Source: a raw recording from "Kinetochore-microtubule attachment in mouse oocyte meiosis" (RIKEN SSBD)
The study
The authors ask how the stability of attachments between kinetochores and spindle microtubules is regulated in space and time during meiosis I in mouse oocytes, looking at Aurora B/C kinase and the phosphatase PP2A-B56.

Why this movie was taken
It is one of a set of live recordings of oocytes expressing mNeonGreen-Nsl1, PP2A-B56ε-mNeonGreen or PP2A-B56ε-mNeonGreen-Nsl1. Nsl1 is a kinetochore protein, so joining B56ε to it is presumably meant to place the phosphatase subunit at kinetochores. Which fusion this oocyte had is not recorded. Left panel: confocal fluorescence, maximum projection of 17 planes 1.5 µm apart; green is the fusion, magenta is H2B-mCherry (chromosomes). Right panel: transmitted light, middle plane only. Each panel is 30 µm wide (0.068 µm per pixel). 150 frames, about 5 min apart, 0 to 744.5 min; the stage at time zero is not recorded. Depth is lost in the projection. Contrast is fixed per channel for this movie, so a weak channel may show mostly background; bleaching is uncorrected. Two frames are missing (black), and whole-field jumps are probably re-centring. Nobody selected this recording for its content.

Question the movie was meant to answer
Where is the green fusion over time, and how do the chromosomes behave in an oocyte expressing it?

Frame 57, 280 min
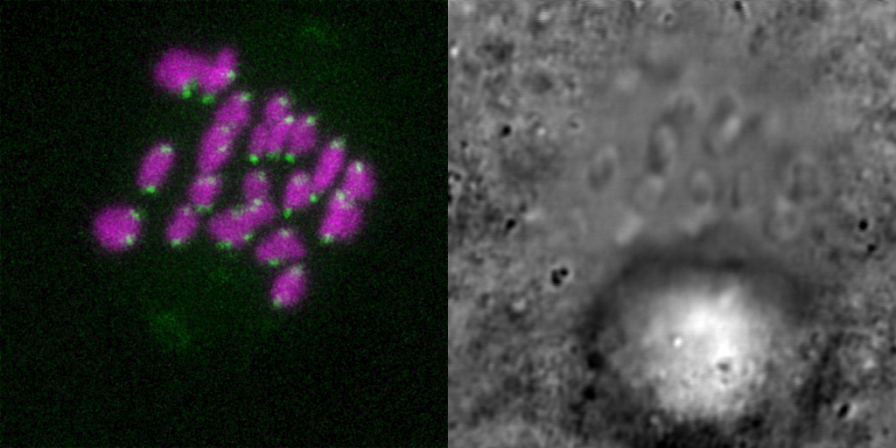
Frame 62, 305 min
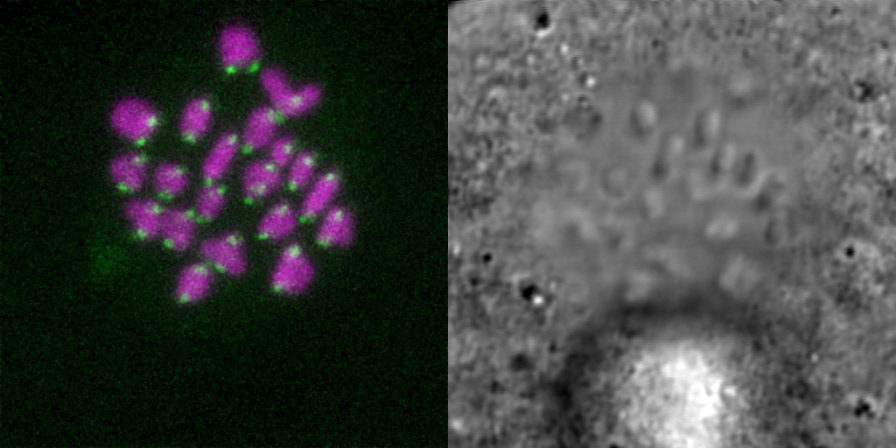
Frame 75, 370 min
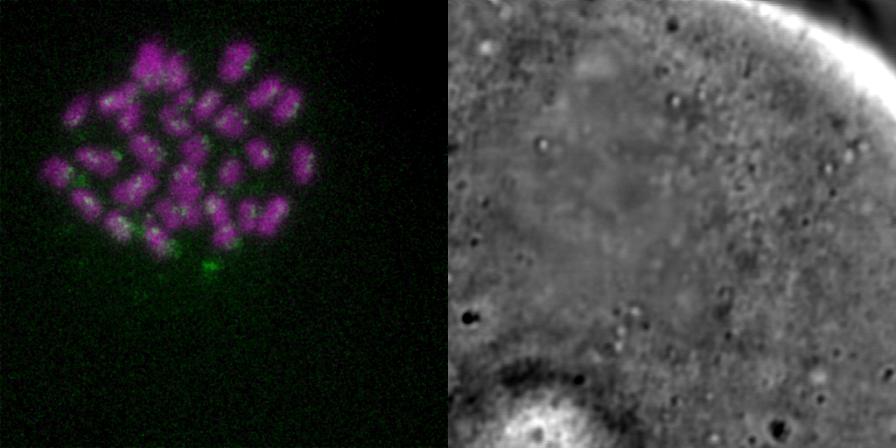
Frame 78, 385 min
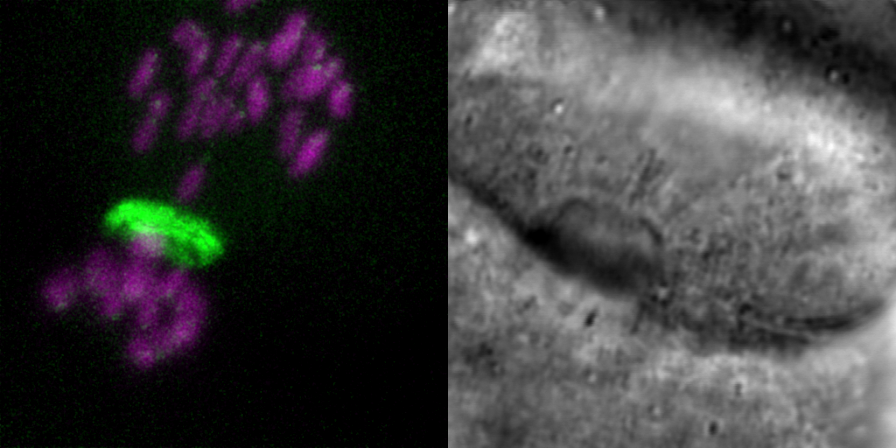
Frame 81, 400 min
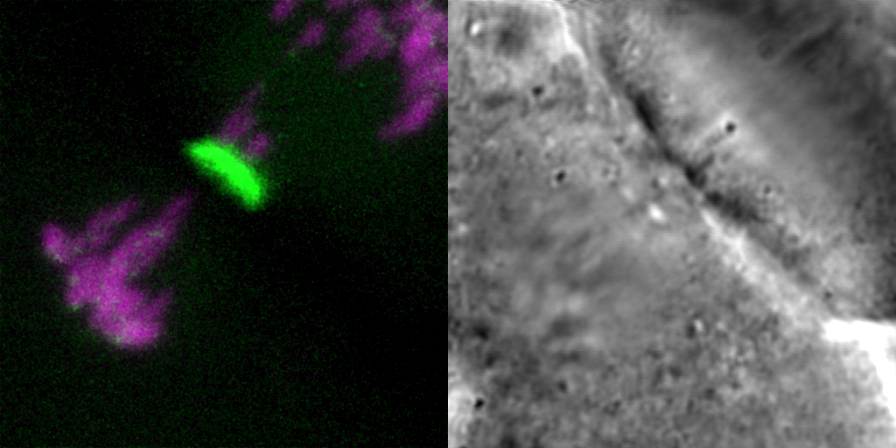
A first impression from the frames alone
Anaphase I starts while three peripheral bivalents still hold both kinetochore groups on the inward side. Seen: the two round bodies and the V keep their fusion foci together facing the array through 360 min, while the others carry end-to-end foci. At 365-370 min the body count rises and separation begins, about 5.5 h after envelope breakdown. Known: the mouse oocyte checkpoint responds weakly to a few misaligned bivalents. Inference: these bivalents may be syntelic or laterally attached yet checkpoint-silent, which is what kinetochore-tethered phosphatase could produce by stabilising wrong attachments. Without a control, normal checkpoint weakness explains it equally well.

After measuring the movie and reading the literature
One of three rim chromosome pairs looks misoriented
Three chromosome pairs at the rim of one mouse egg's spindle keep both attachment points on their inner side before division, but only one of the three has them lying across the spindle, and whether it was still wrong when division began, or went to the wrong cell, cannot be seen.

The first reader proposed that anaphase I began while three rim bivalents, wrongly attached but checkpoint-silent, kept both kinetochore groups on their inner side. The deciding test, the direction of each focus pair against the spindle axis, goes against this for one of the three, gives no support for a second, and supports it for the third.

The inner-side placement is real for 3 of 3: offsets of 0.73-1.31 µm, against at most 0.56 µm for other peripheral bodies. The contrast with end-to-end foci elsewhere does not hold in the last 45 min. The spindle is then seen end-on, pole clouds are no longer visible beside the chromosomes, and every pair converges in the maximum projection. Projection therefore produced part of the observation.

While the spindle was still tilted, up to 15 other bivalents per frame supply the axis. The left round body is within 7° of it in 8 of 8 frames. The V is tilted by 10-27° in frames 56-64 and 43° in the nearly end-on frame 65, beyond every reference in three of four frames, yet most of its separation is axial until then. The top round body is 53-87° off axis in 7 of 7 frames 59-65, more than any reference, with only 0.07-0.38 µm of axial separation in the four frames of a check.

Same side is thus not same pole. Bi-oriented bivalents at the spindle surface can bulge outwards; in other3, 4 of 4 rim bivalents measured in frame 44 are within about 11° of horizontal, as are the inner ones, although their inward offset is smaller.

The top body was probably not bi-oriented at 290-320 min (80%). Against this, it looked roughly axial in frames 49-54, measured 64° in frame 56, and sometimes shows three or four spots. Whether it was still misoriented when anaphase appeared at 365 min (about 60%) is inferred: it retains an in-plane pair, but its spread is not always the largest. Its segregation could not be followed, and MII counts are too noisy.

Cause and mechanism are untested. Microtubules and checkpoint proteins are not imaged, the fusion is unrecorded and no control is identifiable. One misoriented bivalent at anaphase I is compatible with the weak checkpoint response stated in PMC3898714, and frequent attachment errors are in the source abstract. The source paper could not be read. What remains is one bivalent of 20 in one oocyte, a single example of a known kind.

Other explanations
1. All three bivalents wrongly attached and checkpoint-silent (first reader): about 2%; L contradicts it in 8 of 8 frames.
2. V alone wrongly attached: about 20%; its tilt exceeds all references in 3 of 4 frames of a check, but most of its separation is axial.
3. T corrected between frames 65 and 74 and was normal at anaphase: about 25%; end-on frames cannot exclude it.
4. T bi-oriented throughout, its pair misread (sister foci, overlap): about 15-20%. A homologue's kinetochores hidden elsewhere is unlikely in a full projection, unless outside the imaged planes.
5. Kinetochore-tethered phosphatase as the cause: about 6%. The green midzone at anaphase fits a B56-containing fusion better than Nsl1 alone (general knowledge, inference), but there is no identified control. Timing does not help: other2 reaches anaphase near 360 min of recording, other3 about 7 h after breakdown.
6. Ordinary weak checkpoint response to one misoriented bivalent: if T is misoriented at anaphase, this suffices; about 50%.

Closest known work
Nearest opened: PMC3898714. It states that the first meiotic division is unaffected by rare achiasmatic chromosomes or misaligned bivalents and that the checkpoint response to a few is weak. Same: anaphase I with a possibly misoriented bivalent. Differs: a cohesin experiment, no B56 fusion. Left as new: only one individual example, with the focus pair measured against the axis.
PMC3220673 (opened): a single bivalent in an oocyte half keeps the checkpoint active; defines 'SAC escape' and 'SAC deceive'. Same: checkpoint-silent category. Differs: bisected oocytes.
PMC7072534 (opened): review; microtubule stabilisation, biorientation and APC/C activation proposed to be timed independently. Differs: no such movie.
PMC6680117 (abstract only): over 20% merotelic or lateral attachments in metaphase II, under 1% lagging. Differs: meiosis II.
PMC4755749 (abstract only): bivalents rotated by 90° in human MI. Same: off-axis bivalents. Differs: human, split sister kinetochores.

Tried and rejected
Inward offset alone as evidence of wrong attachment: L has about 1 µm and is on axis.
Judging bi-orientation in end-on frames 66-73: all pairs collapse. Frame 65 is nearly end-on and weak evidence (reference SD 14°).
Segregation outcome: MII counts scatter from 17 to 24, mode near 20, and the same counter gives 20-23 for a known 20 in MI. Trailing chromosomes occur in frames 77-79 but cannot be traced to T, which is lost between frames 74 and 76.
Anaphase timing as a sign of premature onset: no identified control.
Checkpoint, microtubule and 3D tests proposed by the reader: cannot be run on these projected data.
Searches for peripheral bivalent geometry in mouse MI gave no closer paper.

